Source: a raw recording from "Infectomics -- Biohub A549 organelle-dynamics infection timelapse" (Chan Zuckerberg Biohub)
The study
Live A549 human lung adenocarcinoma cells carrying a fluorescent organelle reporter are filmed on a combined label-free and light-sheet microscope, either uninfected or with Zika or dengue virus, to record organelle dynamics during infection. With this marker the archive holds 12 uninfected, 6 Zika and 12 dengue fields.

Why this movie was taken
It is one dengue field (MOI 5, well C2) of this systematic collection, not chosen for what it shows; it may be uneventful. Top panel: fluorescence, green = G3BP1, a cytosolic protein that gathers in stress granules. A viral sensor (magenta) is listed, but this well shows only background there, so its cells appear to lack it; nothing reports which cells are infected. Bottom panel: label-free phase, same field, one plane. 44 frames, 27.6 min apart, from 4 h to 23.8 h after infection (taking the archive's 'hours post perturbation' as the first frame). 0.183 µm per pixel; field about 167 µm wide. Fluorescence is a projection that may not span the whole cell depth, shown at gamma 0.7 with fixed contrast; the brightest parts can saturate. Bleaching, drift and focus are uncorrected. Other C2 fields may overlap this one.

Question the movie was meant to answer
Does the distribution of G3BP1, or the cells' appearance in phase, change over this period after adding dengue virus, and if so when and in which cells?

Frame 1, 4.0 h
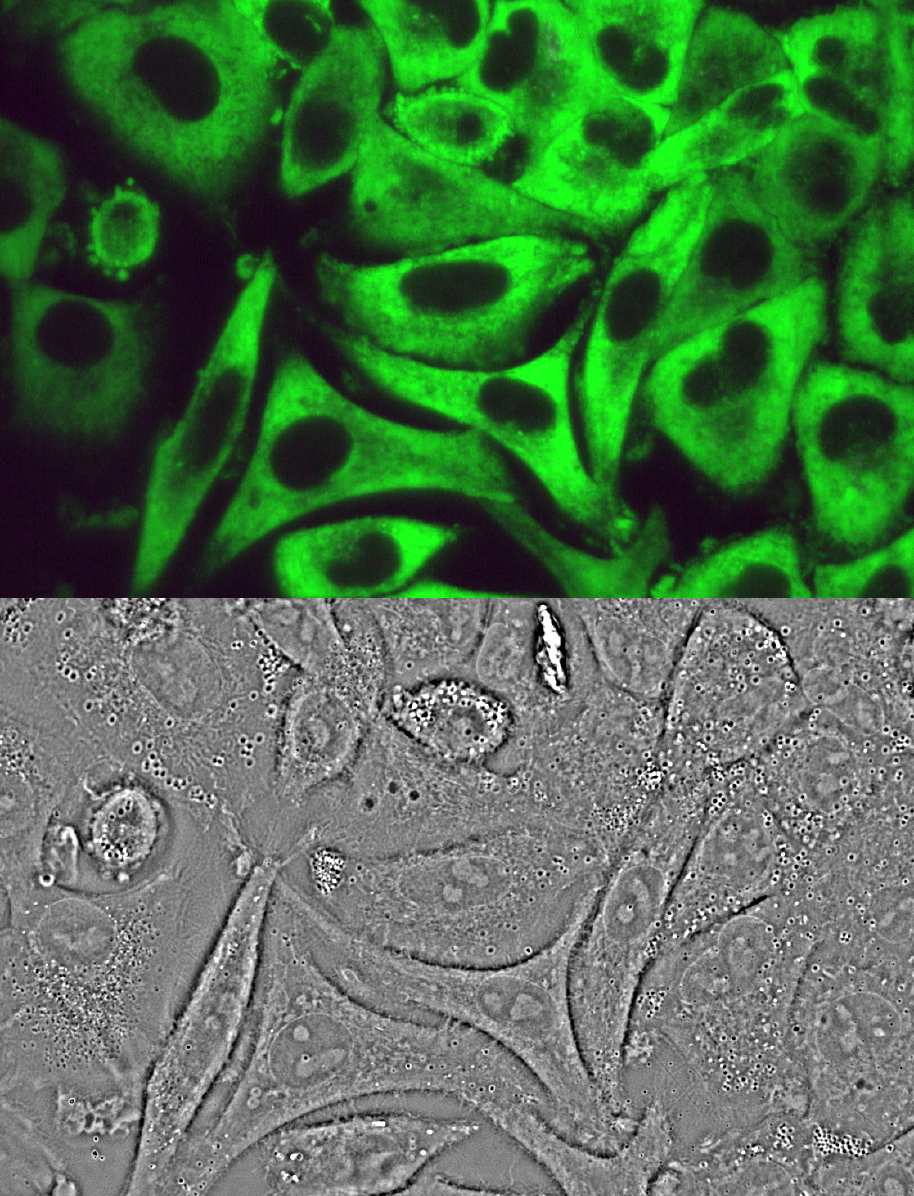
These A549 lung epithelial cells carry G3BP1, an RNA-binding protein that normally stays dispersed in the cytosol. When stress stalls translation, usually through eIF2α phosphorylation, untranslated mRNAs are released from polysomes, and G3BP1 binds them and condenses into stress granules within minutes. Dengue could push this switch either way. Its double-stranded RNA intermediates, made on remodelled ER membranes, can activate the kinase PKR, yet in other work flaviviruses often suppress granule assembly, and dengue's non-coding subgenomic RNA binds G3BP1. The movie asks which outcome appears, and in which cells.

At 4 h the switch is off: G3BP1 fills the cytoplasm smoothly, is excluded from the nuclei, and forms no clear granules, although small foci could be hidden in the brightest, saturated cells. Differences in brightness between neighbours probably reflect reporter level and cell thickness. Most cells are spread and adherent, with sharp nuclear outlines and prominent nucleoli in phase, and many hold small refractile granules, probably lipid droplets or other vesicles. Two compact cells with knobbly, blebbed margins, one isolated and one within the crowded group, look stressed or dying; this early, dengue need not be the cause. Entry and first translation are probably under way in infected cells, but nothing here identifies them.

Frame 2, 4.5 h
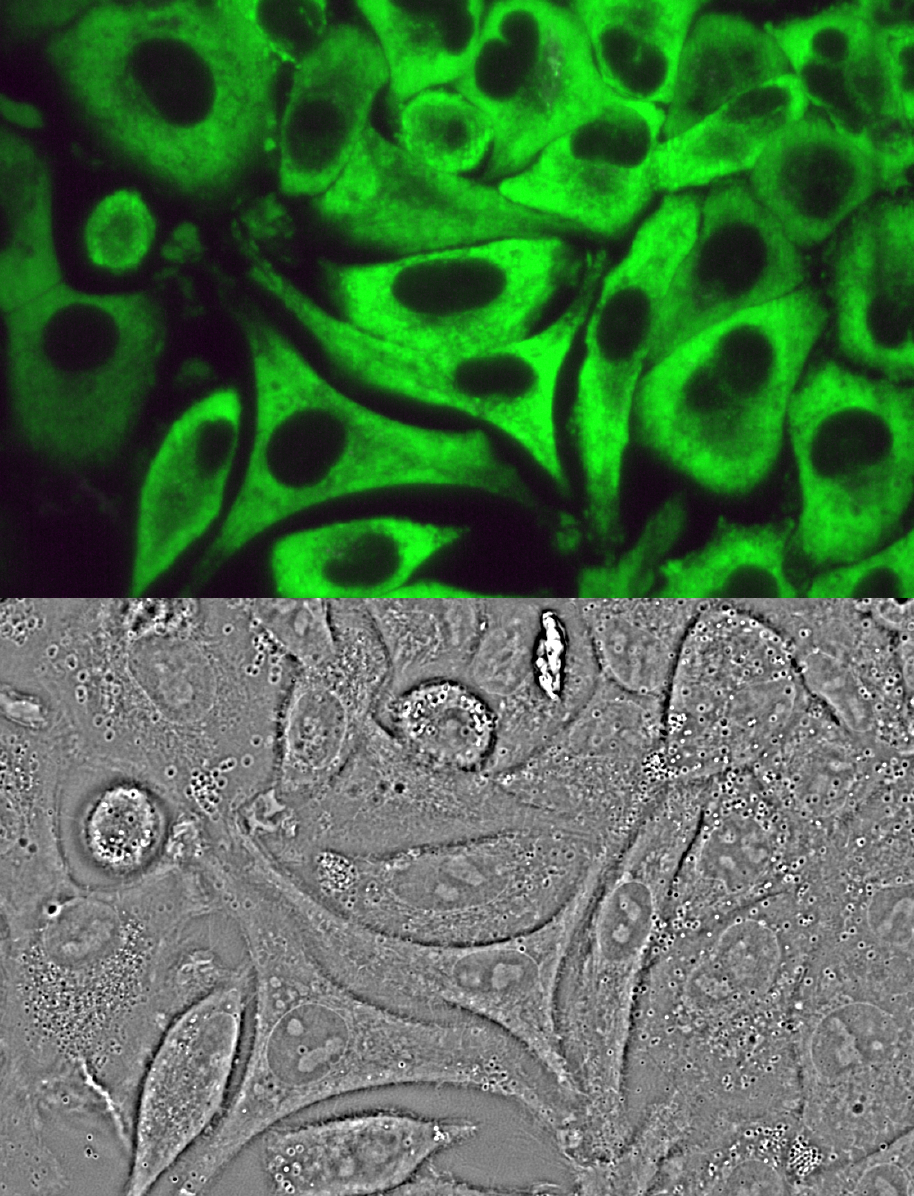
The switch stays off: G3BP1 remains smooth in the cytosol and out of the interphase nuclei, with no clear granules, so no cell shows a visible stress-granule response half an hour on.

What changes is adhesion and shape. The spindle cell at the edge of the group has let go of its long upper tip and shortened into a thicker body, its nucleus now near the blunt end. That fits tail release, in which adhesions fail and actomyosin contraction pulls the cell body in, ordinary behaviour for motile A549 cells. A neighbouring cell now sends a thin process toward the site the tip vacated.

Both compact cells have lost most of their knobbly blebs and become rounder and smoother, while keeping their G3BP1. This weakens my earlier reading of dying cells: bleb retraction needs a working actin cortex, so they may be stressed or poorly attached but alive. None of this can be assigned to dengue.

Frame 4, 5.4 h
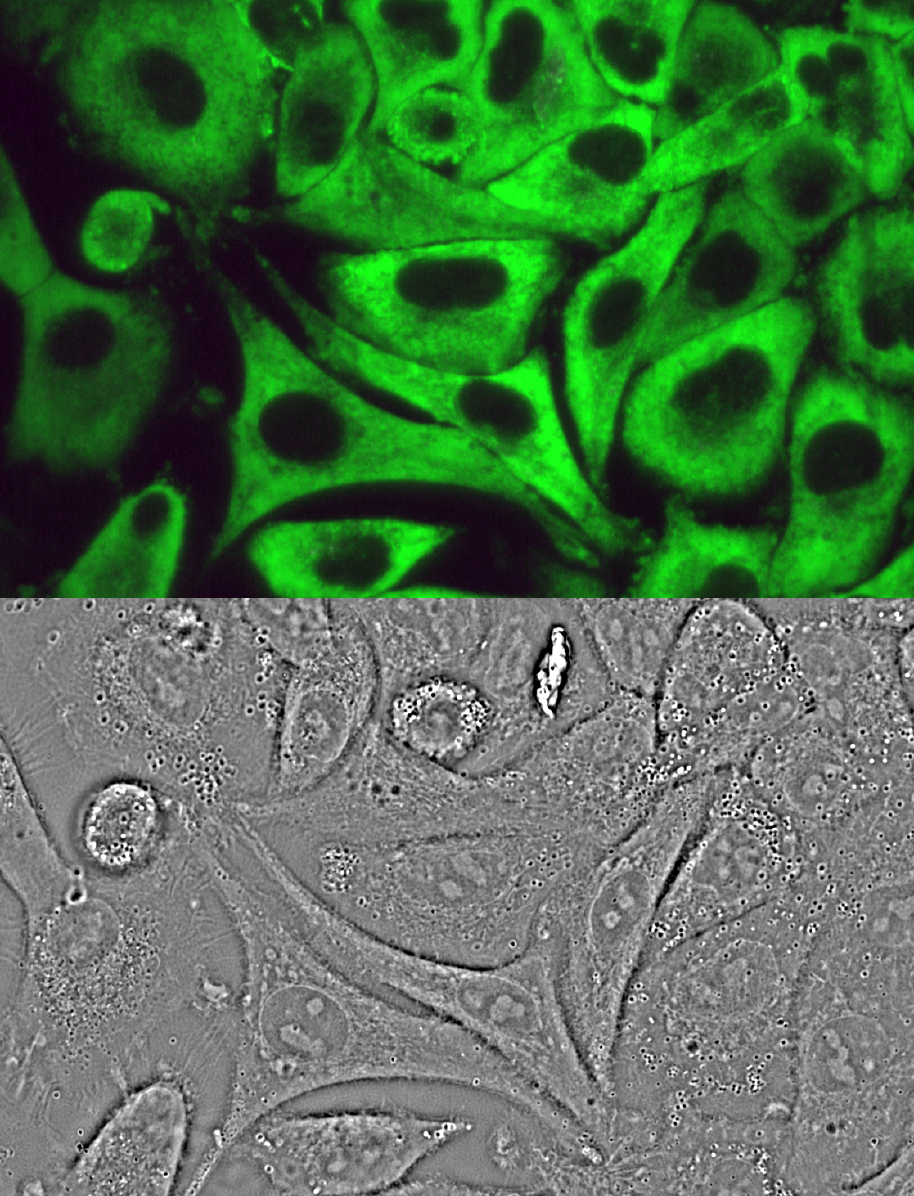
The G3BP1 switch stays off: the reporter remains smooth in the cytosol of the spread cells, and no cell assembles clear granules by 5.4 h. Brighter lumps at the ruffled contact between the central cells at 4.9 h largely disperse by 5.4 h, so they were probably thick membrane folds.

The epithelial cells instead continue to remodel their adhesions. The free spindle cell, still anchored at 4.9 h, then pulls its blunt rear and nucleus away by roughly 15–20 µm within half an hour, a step that fits abrupt rear release. The central triangular cell has already withdrawn its thin upper arm by 4.9 h and pushes its lower arm outward, while the adjacent triangular cell advances beside it and largely closes their gap.

The isolated compact cell now extends a thin process, and the crowded one shows knobbly margins again. Its blebbing is therefore reversible, supporting a live, active cortex. None of this distinguishes infection from ordinary motility.

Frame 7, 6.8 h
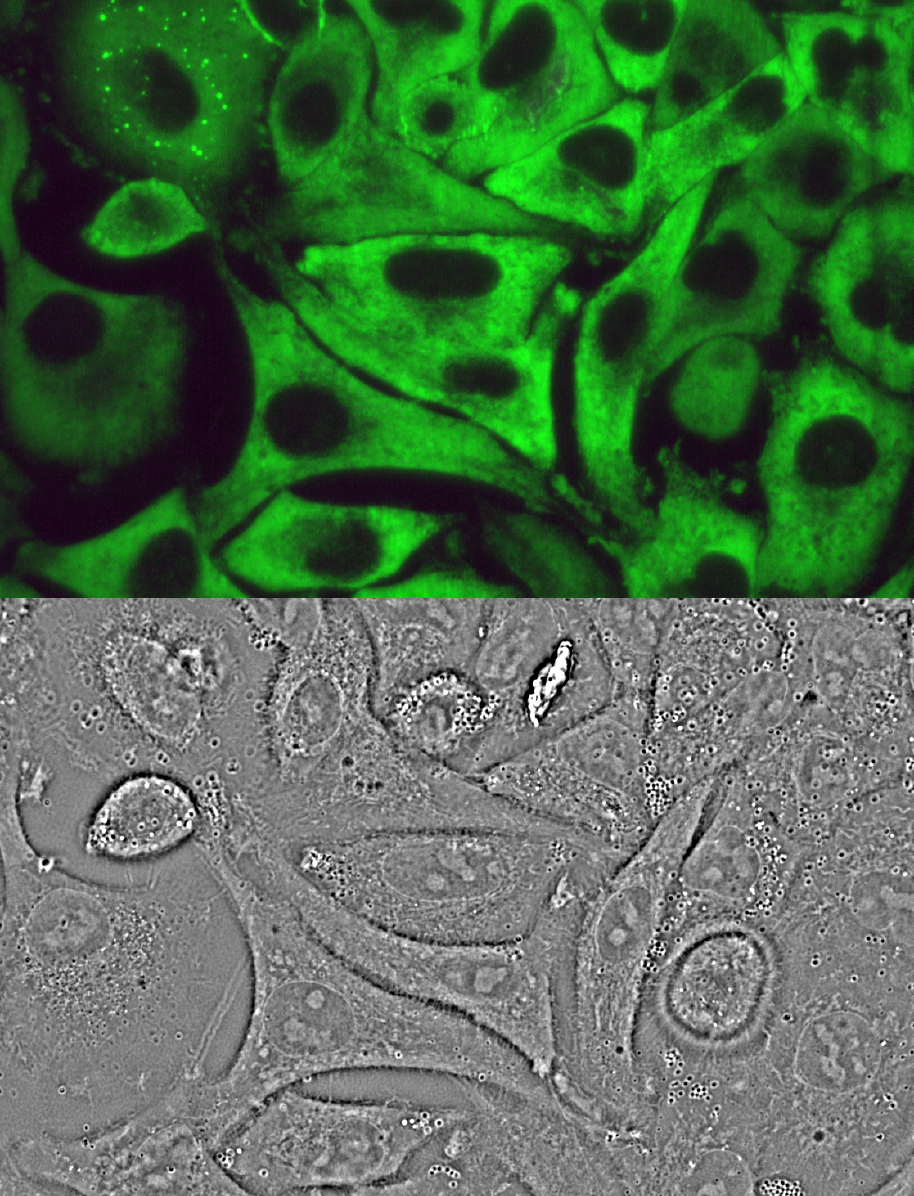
One cell has switched on G3BP1 condensation: the large, flat cell above the isolated compact cell is smooth at 5.8 h, carries scattered cytoplasmic puncta by 6.3 h, and at 6.8 h holds brighter foci while its diffuse G3BP1 looks dimmer. This fits stress granules assembling and growing as stalled mRNAs recruit the cytosolic pool. PKR sensing of dengue RNA could be the trigger, but another local stress is possible and infection is unmarked. Its neighbours stay smooth, so the response is cell-autonomous; phase shows no matching change.

The large cell beside the right-hand spindle rounds up between 6.3 and 6.8 h. Its G3BP1 now spreads through most of the former nuclear area, suggesting nuclear envelope breakdown and mitotic entry; detachment or death remains possible until it divides.

The isolated compact cell elongates into a lemon shape, further evidence that it is alive. The central triangular cell retracts the lower arm it had pushed out, while the adjacent triangular cell stays extended beneath it.

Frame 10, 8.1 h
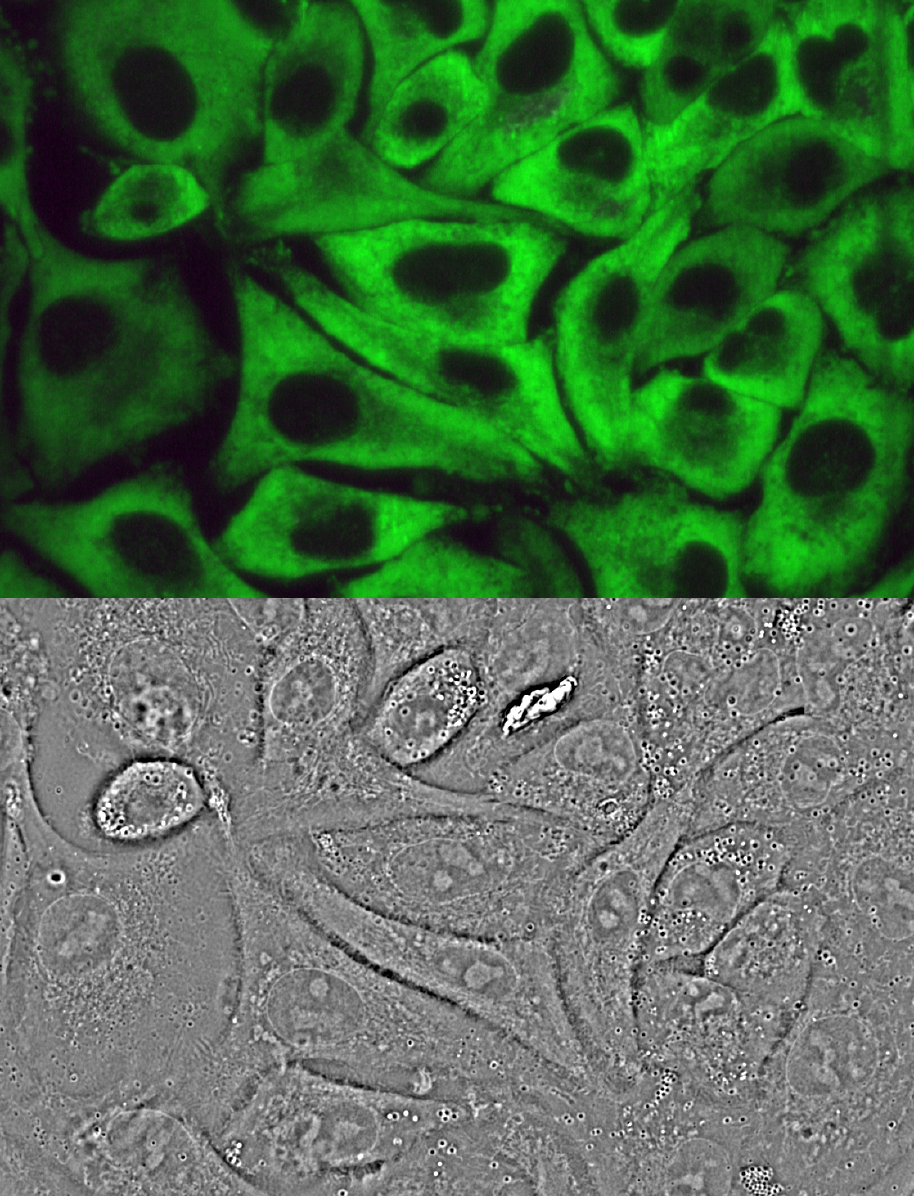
The G3BP1 switch has turned back off in the one responding cell. The large flat cell still holds distinct puncta at 7.2 h, has fewer and fainter ones at 7.7 h, and is smooth by 8.1 h, with its diffuse G3BP1 brighter again. This fits stress granules dissolving as translation restarts and mRNAs leave the condensates; the diffuse recovery argues against focus loss alone. The episode lasted roughly 1.5–2 h. GADD34-driven eIF2α dephosphorylation could be the off-signal, and in hepatitis C-infected cells granules cycle this way, but whether this cell is infected is unknown. No other cell forms clear granules.

The rounded cell was mitotic: two daughters are separate by 7.2 h and have respread by 8.1 h. Their nuclei exclude G3BP1 increasingly well as envelopes re-form, one appearing lobed.

The crowded compact cell loses its knobbly margin and broadens into a smooth oval, again showing reversible blebbing, while the large flat cell below the isolated one spreads into its gap.

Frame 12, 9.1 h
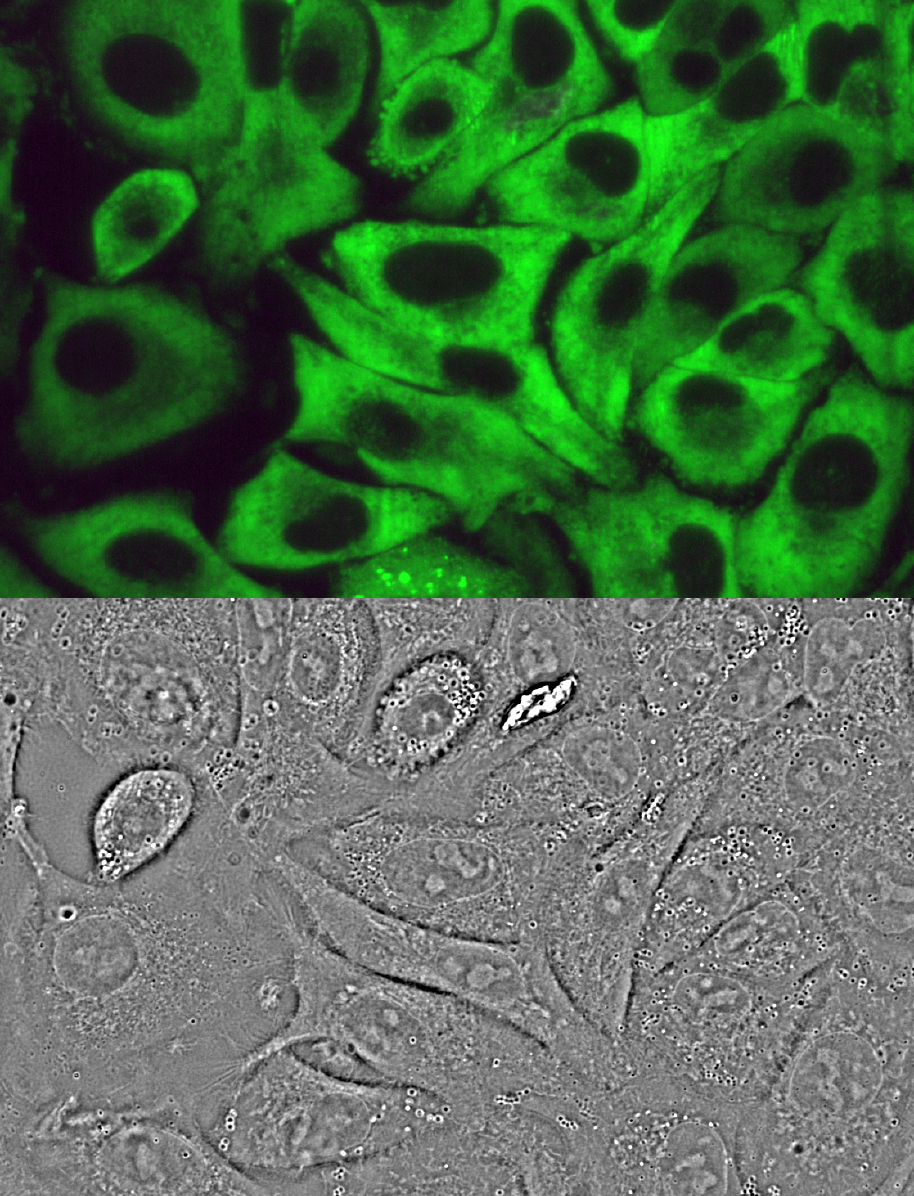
A second cell has switched on G3BP1 condensation: the cell cut off by the lower edge of the field is smooth at 8.1 h, carries many small puncta at 8.6 h, and by 9.1 h holds fewer, larger foci over dimmer diffuse G3BP1. This fits stress granules nucleating on stalled mRNAs, then growing by fusion and recruitment. The first responder, several cells away, stays smooth, so the episodes are asynchronous and probably reflect each cell's own stress threshold. PKR activation remains possible, but infection is unmarked.

The flat cell beneath the upper group withdraws its long arm by 8.6 h. Between 8.6 and 9.1 h the left-hand triangular cell pulls in its rear and moves its nucleus inward by about 10 µm, while the neighbouring flat cell extends a thin lamella into the vacated space.

The crowded compact cell tapers, then blebs again, still without clear internal granules; the mitotic daughters keep flattening.

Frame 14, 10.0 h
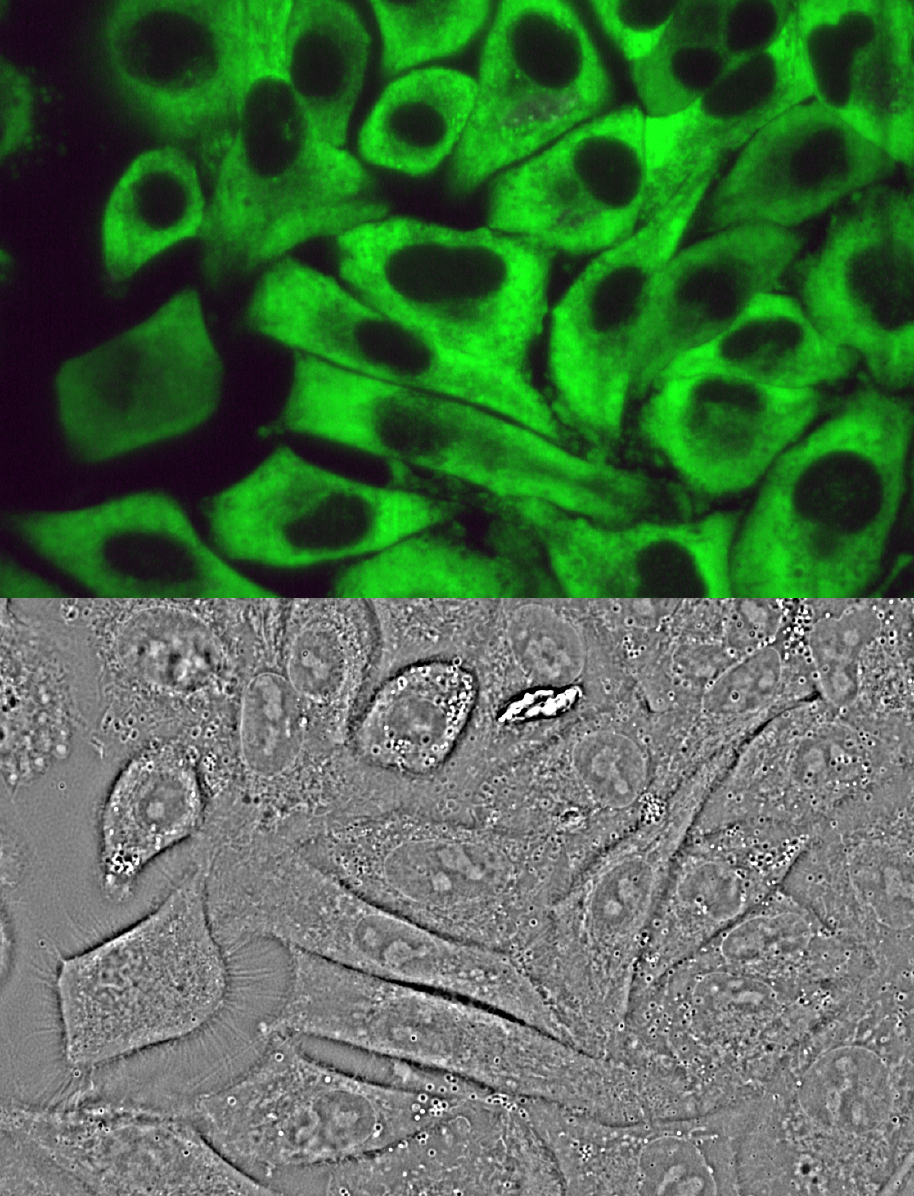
The second responder has also turned G3BP1 condensation back off. The cell cut off by the lower edge still holds bright foci at 9.5 h and is smooth by 10.0 h, with its diffuse G3BP1 brighter again. Its episode lasted about 1–1.5 h, so both responses have been transient, consistent with a reversible translation block. Infection remains one possible trigger among others, and no other cell shows clear granules.

The large flat cell below the isolated compact one appears to enter mitosis. Between 9.5 and 10.0 h it contracts into a compact polygon, leaving retraction fibres attached around it, while G3BP1 fills its nuclear area and the nuclear outline disappears in phase, fitting envelope breakdown.

The central spindle cell broadens its leading end from 9.5 h, then moves its nucleus about 13 µm toward it, probably pulled by actomyosin. The crowded compact cell forms larger blebs at 9.5 h and retracts them by 10.0 h, so its cortex still works.

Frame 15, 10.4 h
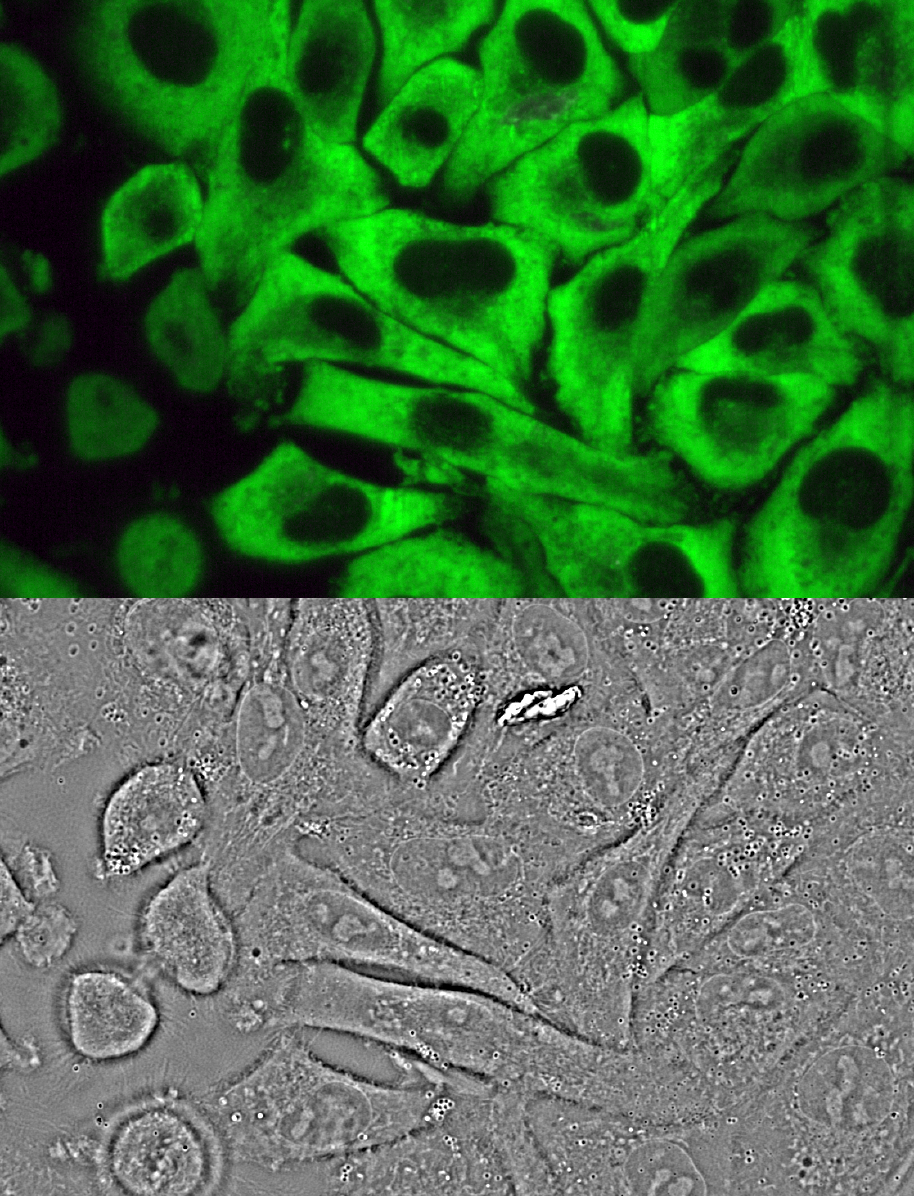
The polygonal cell has completed its division, confirming the mitotic entry inferred at 10.0 h. By 10.4 h two compact daughters lie in its former footprint, close together and apparently still linked by a thin strand in phase that could be a midbody bridge. Each shows only a small, faint area of G3BP1 exclusion, fitting nuclei that are just re-forming.

The flat cell at the lower left corner now rounds up. Within one interval it draws in its long arms to a near-sphere, and G3BP1 fills its former nuclear area, which probably marks envelope breakdown and a third mitosis. Detachment or death is not excluded until it divides. Repeated divisions suggest that dengue exposure has not halted cycling across this population, whichever cells are infected.

G3BP1 condensation stays off in every cell, including these mitotic ones. The triangular cell bordering the daughters advances toward them, carrying its nucleus about 10 µm, while lumpy, blebbed cell material appears at the left edge, its origin unclear.

